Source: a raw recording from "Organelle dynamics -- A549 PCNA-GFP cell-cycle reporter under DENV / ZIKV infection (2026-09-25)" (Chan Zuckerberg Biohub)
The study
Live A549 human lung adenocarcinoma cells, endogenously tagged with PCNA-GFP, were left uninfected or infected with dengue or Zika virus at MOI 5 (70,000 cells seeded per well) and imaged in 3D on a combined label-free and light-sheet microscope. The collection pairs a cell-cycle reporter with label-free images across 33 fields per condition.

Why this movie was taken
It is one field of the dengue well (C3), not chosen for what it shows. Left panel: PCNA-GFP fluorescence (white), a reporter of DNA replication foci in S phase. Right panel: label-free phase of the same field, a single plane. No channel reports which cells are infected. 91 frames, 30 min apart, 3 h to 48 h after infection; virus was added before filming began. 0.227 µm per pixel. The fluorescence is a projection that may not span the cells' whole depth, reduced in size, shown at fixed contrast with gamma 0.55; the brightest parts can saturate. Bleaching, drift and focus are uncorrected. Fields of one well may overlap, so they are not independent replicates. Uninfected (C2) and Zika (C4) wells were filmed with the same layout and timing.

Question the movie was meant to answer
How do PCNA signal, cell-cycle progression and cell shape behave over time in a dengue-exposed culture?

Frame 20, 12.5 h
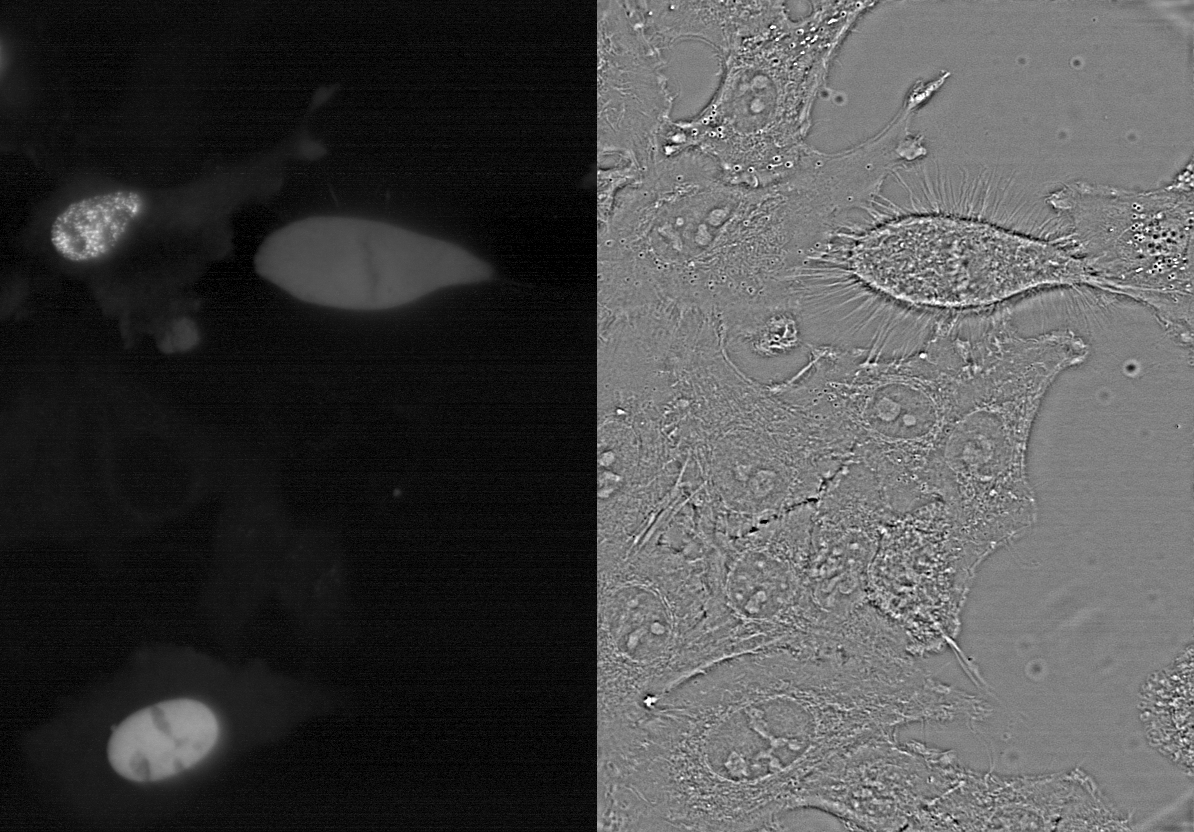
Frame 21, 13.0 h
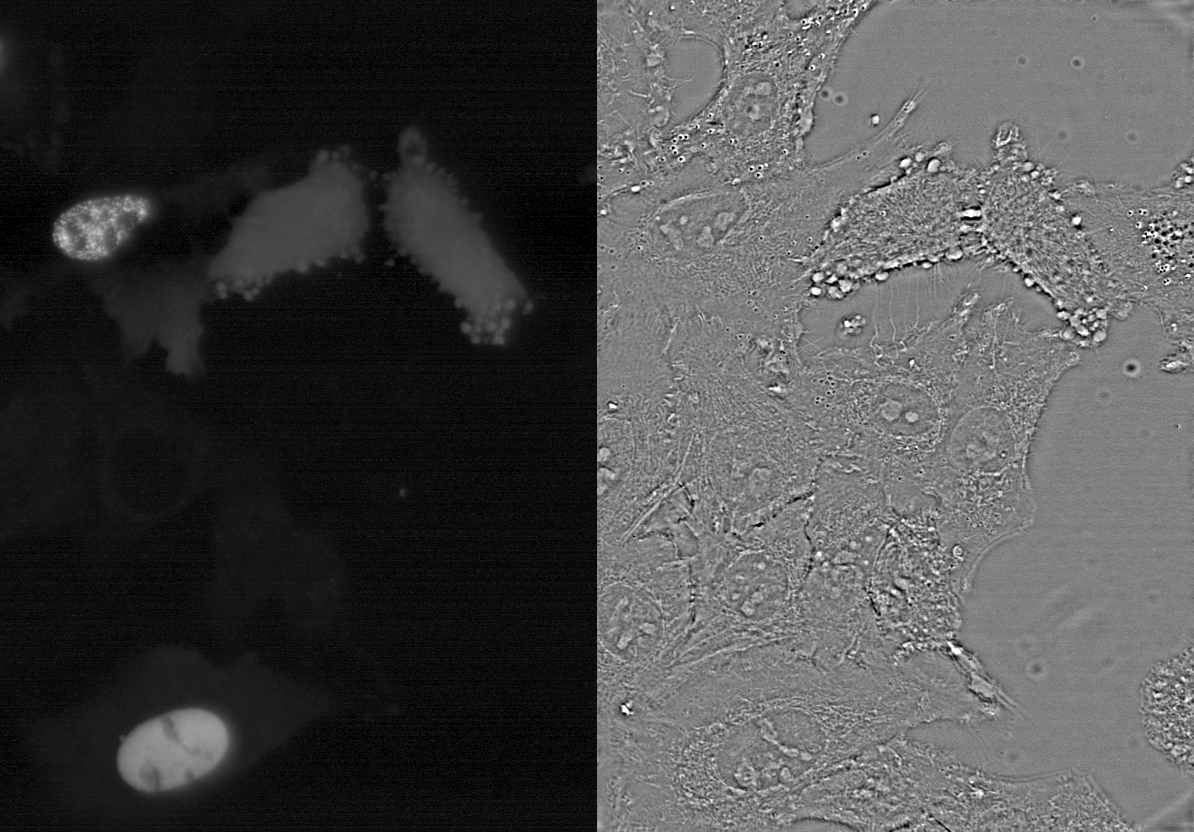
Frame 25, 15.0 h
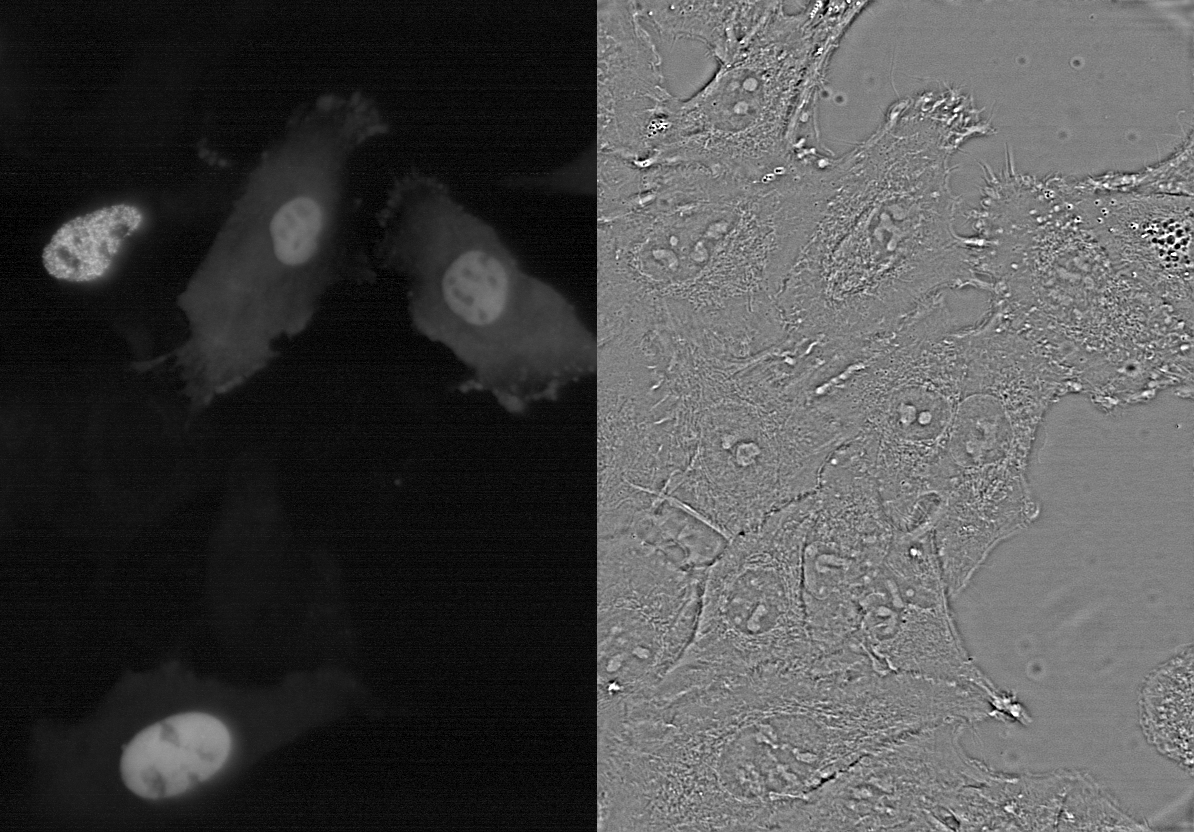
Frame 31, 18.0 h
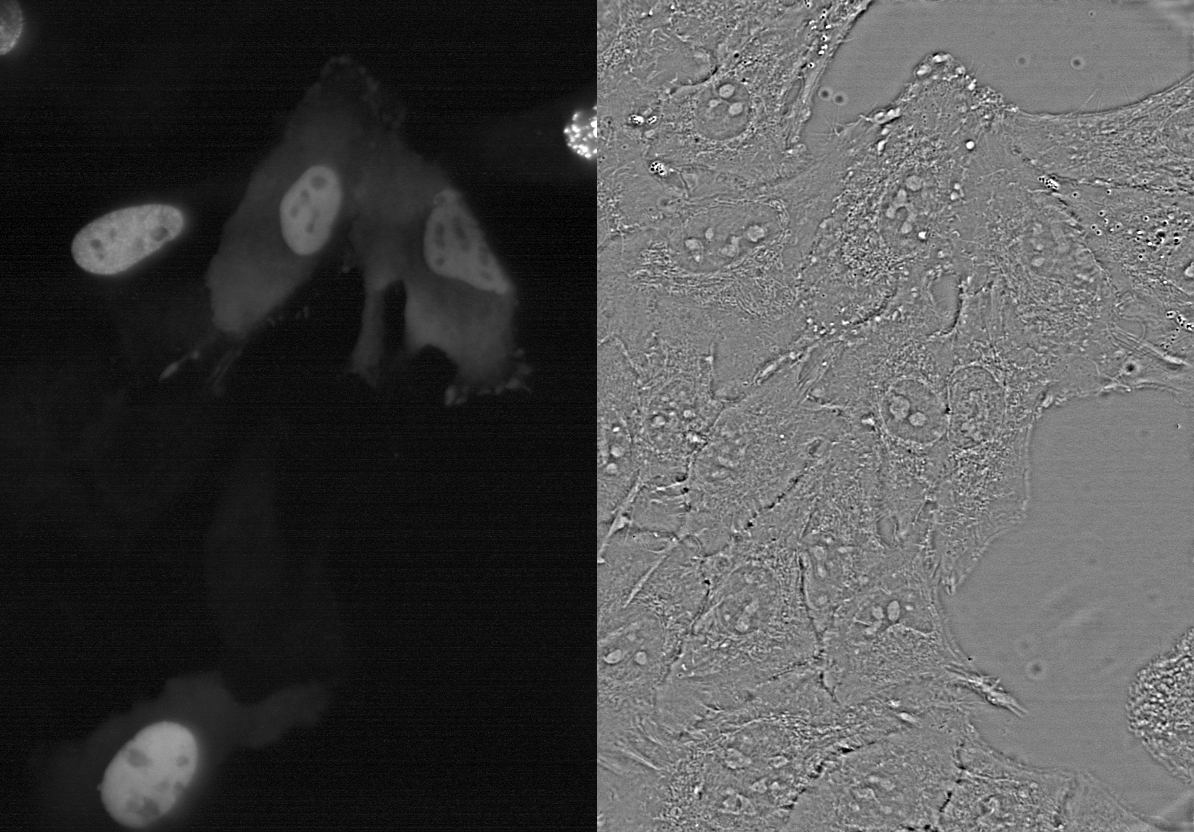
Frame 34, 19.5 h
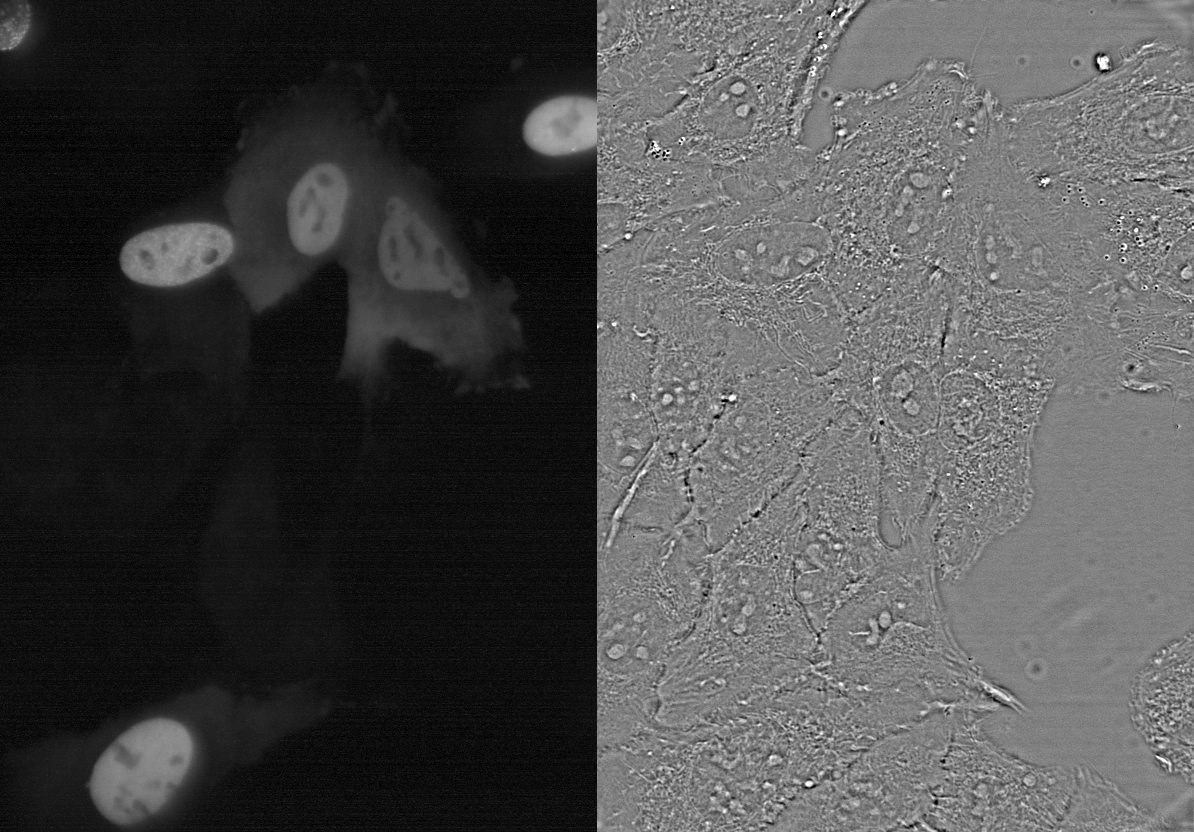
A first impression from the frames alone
S-like phase fades without coarse late foci, then a G2-like wait of at least 8.5 h ends in death. Seen: PCNA foci are strongest at 12.5-17 h, almost vanish at 18-25 h, return as fine puncta at 25.5-27 h and clear by 28.5 h. The bright, coarse late foci of the central, lowest and marginal cells never appear. No mitosis follows, and the cell collapses by 37.5 h. Known: PCNA foci normally coarsen in late S. Inferred: fork firing may have been throttled, leaving late domains under-replicated and a checkpoint engaged. The total S-like duration is within the uninfected range, so the pattern is abnormal rather than the timing. One cell.

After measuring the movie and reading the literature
DNA copying fades midway in dengue-exposed cells
In a dengue-exposed culture, six of nine tracked cells whose DNA copying ended 17 hours or more after virus was added lost their copying spots without the usual bright final stage, which none of twelve such endings in uninfected fields did, but nothing shows which cells were infected or that the virus was the cause.

What could not be tested comes first. Nothing marks infected cells; there is no EdU, DNA content or damage marker; the Zika field could not be opened; and there is one well per condition.

A cell replicating its DNA shows PCNA in fine spots, then in coarse bright spots late in S phase, then evenly before mitosis. In three uninfected fields, 12 of 12 tracked S-phase exits had the late rise (texture index 0.167-0.329, exit within 1.5 h). Two of the 12 are imperfect cases, leaving 10 of 10.

The daughter cell in question departs from this. It enters S at 12.5 h with a normal burst (0.19), fades to 0.08 at 18 h, shows faint puncta near 26 h, clears by 28.5 h and collapses at 37.5 h undivided. Its rim and nucleoli stay sharp and total nuclear signal rises while foci fade. Its mother and two neighbours, finishing S before 11 h, had strong late foci.

It is not alone. Across three dengue fields, six of nine S phases ending at 17 h or later faded without the coarse stage, four clearly and two less so. Three did reach the coarse stage, at about 22-27.5 h, and two further cells died in S. The six come from four mothers, all of which had finished S with late foci. One coarse-stage cell lay beside fading neighbours in the same frames.

Other results weaken the claim. Faded nuclei keep slight texture, so loss may be incomplete. The index missed late foci in a lobed, bright nucleus, although the target is neither. The main movie's lowest cell also failed to divide after normal late foci, so failure to divide is not specific to fading. 'G2-like' is unsupported.

The best-supported reading is a stall part-way through S in infected cells. Infection of those cells, a halt in DNA synthesis and the cause are all inferred. Dengue suppresses host translation in A549 (PMC5225315, PMC10653888), and blocking translation slows forks within an hour through histone shortage (PMC7366693, the nearest paper opened). Under hydroxyurea, PCNA foci dissolve and return on release (PMC11765805), so a nucleotide or checkpoint cause, including the first reader's throttled origin firing, would look the same.

No paper comes with the data, and I found none reporting this for dengue. S-phase arrest by other RNA viruses is known, so this is a new case of a known kind. The deciding test is EdU with viral-antigen staining at 16-28 h, with and without restoring translation, across all 33 fields per condition and a second well.

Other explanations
1. Checkpoint or nucleotide shortage (includes the first reader's throttled origin firing): about 0.25 as main cause. For: under hydroxyurea PCNA foci dissolve into the free pool and return on release (PMC11765805). Against: no evidence specific to it; no damage marker. Not separable from a translation cause here.
2. Interferon or other paracrine arrest not needing infection of that cell: about 0.1. Against: neighbours in the same field complete S at the same time.
3. General sickness before death: about 0.15. For: the target and others die. Against: two C3_0146 cells keep intact nuclei to about 48 h, over 20 h after fading.
4. Well-to-well difference unrelated to virus (density, handling, light): about 0.1. One well per condition, so it cannot be excluded; S phases ending before 17 h in the same well are normal, which argues against a constant difference.
5. Normal S with weak late foci: about 0.05. Against: 0 of 12 uninfected exits; the mothers had strong late foci.
6. Focus, bleaching or projection loss: about 0.03. Against: rim and nucleoli stay sharp, total signal rises, neighbours show foci.

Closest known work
Nearest opened: PMC7366693 (passages read): integrated stress response or cycloheximide slows forks within 1 h through histone shortage. Drugs in U2OS, EdU and DNA fibres; virus infection only discussed. Left as new: a mid-S fading of PCNA foci in live cells of a dengue-exposed culture.
PMC5225315 (passages read): DENV represses host translation in Huh7 and A549; DNA replication not addressed in passages read.
PMC10653888 (passages read): A549, p-eIF2alpha peaks at 24 h, DENV4 but not ZIKV arrests translation; no cell-cycle reading in passages read.
PMC11765805 (passages read): live PCNA foci dissolve and return under hydroxyurea; same look, over minutes, different cause.
Not opened, abstract only: PMC9937006 (coronavirus IBV, S-phase arrest via DNA polymerase delta); PMC9235186 (duck hepatitis A virus, S arrest by flow cytometry); PMC9093132 (Zika, DNA damage and unscheduled mitotic entry in neural progenitors); PMC4448323 (PCNA patterns define S sub-stages).

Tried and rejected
Focus loss, bleaching, saturation and repeated frames do not explain the target. The first rim-sharpness script returned no values and was fixed. Total S duration as the abnormality: rejected, first to last foci (12.5-28 h) lie within the control range. A mid-S dip alone: rejected, controls dip too. 'G2-like wait': not accepted. Failure to divide as specific to fading: rejected, since the main movie's lowest cell made normal late foci, then died at ~21 h without mitosis after a ~12 h wait. Lobed nuclei and debris tracks (main #6, #8) were not counted as fades. No significance test is offered: cells are siblings, fields may overlap, and there is one well per condition.
Could the projection, averaging or excerpting have produced it? The projection may omit planes, so a few faint late foci could be missed. A simultaneous loss of all coarse foci in sharp-rimmed nuclei, with rising total signal, in three fields, is unlikely from it. Reduced size and gamma were the same for controls, and gamma was undone before measuring. 30-min sampling could miss a coarse stage shorter than 30 min, but control late rises last for hours. Fields were excerpted: only 3 of 33 per condition were examined.

